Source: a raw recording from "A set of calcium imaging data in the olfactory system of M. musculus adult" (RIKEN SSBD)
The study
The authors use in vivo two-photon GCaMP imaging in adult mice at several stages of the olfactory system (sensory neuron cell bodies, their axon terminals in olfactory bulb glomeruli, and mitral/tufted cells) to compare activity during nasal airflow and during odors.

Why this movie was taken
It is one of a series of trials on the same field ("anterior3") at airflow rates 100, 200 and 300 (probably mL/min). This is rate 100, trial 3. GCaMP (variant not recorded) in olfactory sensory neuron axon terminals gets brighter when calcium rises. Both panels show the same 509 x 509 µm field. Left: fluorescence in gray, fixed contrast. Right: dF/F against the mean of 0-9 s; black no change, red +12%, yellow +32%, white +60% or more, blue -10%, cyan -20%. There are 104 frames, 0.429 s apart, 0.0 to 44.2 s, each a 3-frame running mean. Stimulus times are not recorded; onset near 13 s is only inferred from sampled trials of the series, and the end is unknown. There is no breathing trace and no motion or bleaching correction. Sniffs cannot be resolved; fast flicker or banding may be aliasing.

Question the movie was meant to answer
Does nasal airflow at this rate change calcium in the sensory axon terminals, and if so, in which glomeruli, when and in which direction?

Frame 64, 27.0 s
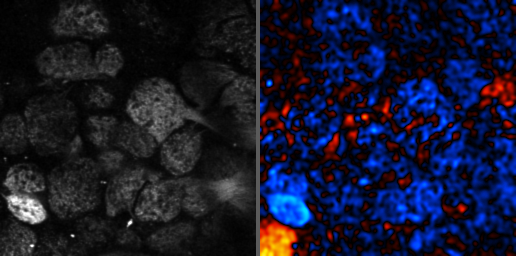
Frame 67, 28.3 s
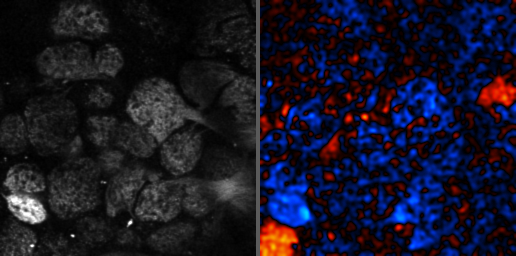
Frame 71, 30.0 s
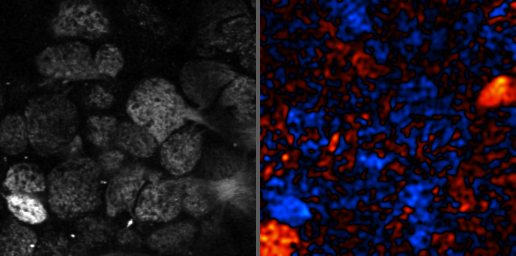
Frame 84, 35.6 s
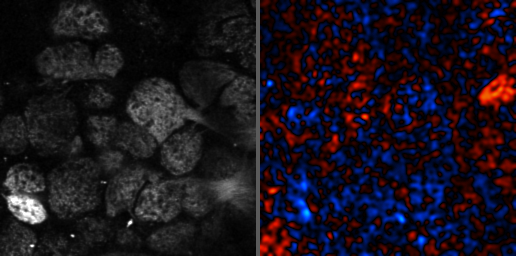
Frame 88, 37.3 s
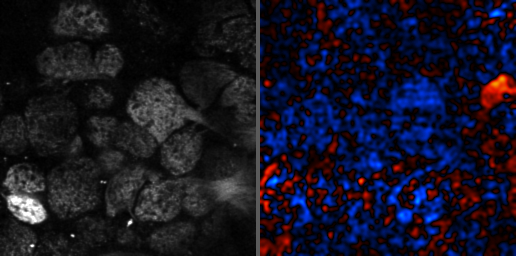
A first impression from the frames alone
One lobe regains calcium after the main response ends and stays raised to the end. Seen: the gain reaches a low near 26.6 s, climbs evenly through the lobe to about 60% of its first peak by 30.0 s, and is still about half of that peak at 44.2 s, when other responders have emptied. Inference: clearance alone cannot make a signal rise again, so input probably returned or inhibition lifted. An off-response or persistent receptor-neuron activity outlasting the stimulus by about 20 s would be notable for clean air. The notes report a late gain in this lobe in every trial examined.

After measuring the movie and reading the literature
One smell-nerve target stays active after airflow stops
In one compartment of one mouse olfactory bulb field, calcium in smell-nerve endings stays raised for about 20 seconds after most airflow responses fade, in 6 of 6 trials; a dip and second rise is clear only in the 3 trials at the lowest airflow, and its cause is untested.

The cause of this signal is untested: there are no blanks, no changes of airflow duration and no breathing trace. What can be established is its presence, place and repeatability.

Air through the nose excites many glomeruli in this field, and most fall toward baseline from about 23.5-24 s, taken as the end of flow (inferred). In this movie the upper lobe of the right-edge glomerulus reaches 40% at 15.0 s, sinks to 7% at 26.6 s, climbs to 25% at 30.0 s and is still 20% at the end, when the adjoining lower lobe is at zero. The first reader's description is correct.

The plateau is robust: 6 of 6 trials, averaging 17-44% over 34-44 s. It keeps the lobe's outline, acts roughly as a gain of the resting image, and comes without measurable in-plane shift or saturation. It decays more slowly than the strongest corner response. Trial 100_4 also has a regional drift, so its size there is less certain.

The second rise is narrower: 3 of 3 trials at rate 100 and 0 of 3 at rates 200 and 300. Patches of similar resting brightness predict only 3.2 of its 14.8 points here, and few patches exceed it. Against this, dim tissue beside the lobe recovers by almost the same percentage, and subtracting those percentages leaves about 2 points. I favour a real lobe-specific rise at low flow (0.7), but shared recovery contributes.

The simplest account is an ordinary airflow response that ends with the flow, plus a slow component that outlasts it and is exposed when the first part has adapted. This is inference. Using the lower lobe as the template for the first part gives a rising remainder in 6 of 6 trials, but two other glomeruli used as templates give a flat or falling one at rates 200 and 300. A universal OFF response is therefore not supported.

Clearance alone cannot produce the low-flow rise, as the first reader said, but odour traces re-entering when flow stops could, and post-odour transients have been ascribed to incomplete nasal clearance. Lifted suppression may help, since another glomerulus is suppressed in flow and recovers later, yet it should not hold calcium above rest. A mechanosensory after-response remains possible.

The probable source paper could not be read. The nearest opened paper reports clean-air flow changes activating ventral-lateral sensory glomeruli; persistent post-odour activity is described for mitral/tufted dendrites. What is left as new, within a limited search, is a long plateau in one sensory compartment after airflow, in one field.

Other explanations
1. Shared background recovery (blood, neuropil, out-of-focus light). For: dim neighbour rises 12.7 points in the same interval; dF/F subtraction of dim neighbour or ring leaves only 2.0-2.2 here, 4.0 and -0.3 in 100_1, 4.5 and 2.5 in 100_4. Against: those regions have half the lobe's baseline light, so equal-percent scaling is a strong assumption; baseline-matched patches predict only 3.2 of 14.8 points here, 2.4 of 10.4 and 0 of 7.2 in the other rate-100 trials. As whole cause of the rise 0.2; of the plateau 0.03.

2. Slow clearance or residual odour (air line, nasal mucus, slow unbinding). For: plateau decays; 200/300 trials show no second rise. Clearance alone does not explain the rate-100 rise, but residual odour re-entering when flow stops could. 0.35 in that wider form.

3. Release from suppression. For: a bright left glomerulus is suppressed 26-39% during flow and recovers over about 6-10 s; in 100_3 the left part of the lobe falls to 3.7% in flow and is 25.5% afterward. Against: release should return to baseline, not hold 20-40% above it; in 100_4 the left part is not suppressed. 0.15.

4. Mechanosensory OFF response to flow end or resumed breathing. For: rate-100 rise follows flow end. Against: lobe active throughout flow at 200/300 with no second rise; never tested by moving the stimulus end. 0.15.

5. Axial shift or two glomeruli overlapping in depth. For: field-edge lobe, slightly lower late texture correlation (0.93-0.97), right-side drift in 100_4. Against: same sharp footprint 6/6, stable large glomerulus (0.96-0.99). As cause of brightening 0.05; mixed compartments remain possible.

2, 3 and 4 can coexist.

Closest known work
NEAREST: PMC6768483 (passages opened). Same: mouse sensory-neuron glomeruli, clean air, response to a flow change; a ventral-lateral glomerulus was strongly activated when vacuum resumed. Differs: lateral bulb, vacuum/pressure, breathing-linked. Left as new: a roughly 20-s plateau in one compartment after airflow, 6/6 trials of one field.

PMC13066794 (passages opened): persistent post-odour responses in mouse glomeruli. Differs: mitral/tufted dendrites, odours; it states sensory neuron activity largely ceases after offset.

PMC3578271 (passages opened): OFF responses in juxtaglomerular cells and 2% of 91 responding glomerular regions, with a duration test. Differs: odour, not selectively sensory terminals; that test is missing here.

PMC6597857 (passages opened): small post-odour transients attributed to incomplete clearance, supporting rival 2; multiphasic excitation rare or absent in sensory neurons.

PMC13116878 (passages opened): airflow drives basal glomerular activity; cites airflow responses in about 50% of glomeruli. PMC8270923 (passages opened): within-glomerulus presynaptic differences in Xenopus. PMC7335155 (passages opened): mixture antagonism in sensory neurons; not post-stimulus dynamics.

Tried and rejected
Display effect: dF/F panel ignored, linearised gray used; the effect is there, no saturation. The supplied 3-frame mean (about 1.3 s) and blur cannot create a rise over several seconds or a 20-s plateau; gamma, 8-bit coding and the unsubtracted detector offset can change percentages, not the sign. Ratio to a dim baseline inflates percent changes in dim tissue, which is why background tests disagree. Windows for the rise were chosen after seeing this movie, then applied unchanged to the others.

Movement: whole-field shift 0.5 px or less in three rate-100 trials, local shift 0.2 px or less in six. Bleaching would lower the signal. Repeated frames: none. Excerpting: all 104 supplied frames used.

Rejected: a raw OFF rise in every trial; at 200/300, 107-211 patches have larger rises. Also withdrawn: my first reading that the residual rises in all six trials regardless of template, and that it starts before flow ends.

NMF splitting varied with trial set; only footprints used. In 100_4, 7 patches rose more than the lobe core and one patch had a late value of 0.402 against 0.328. Baseline upper/lower ratio 0.92-1.02 shows no obvious carry-over, but trial order is unknown. The first ROI script stopped at 300_2 and was rerun fixed.

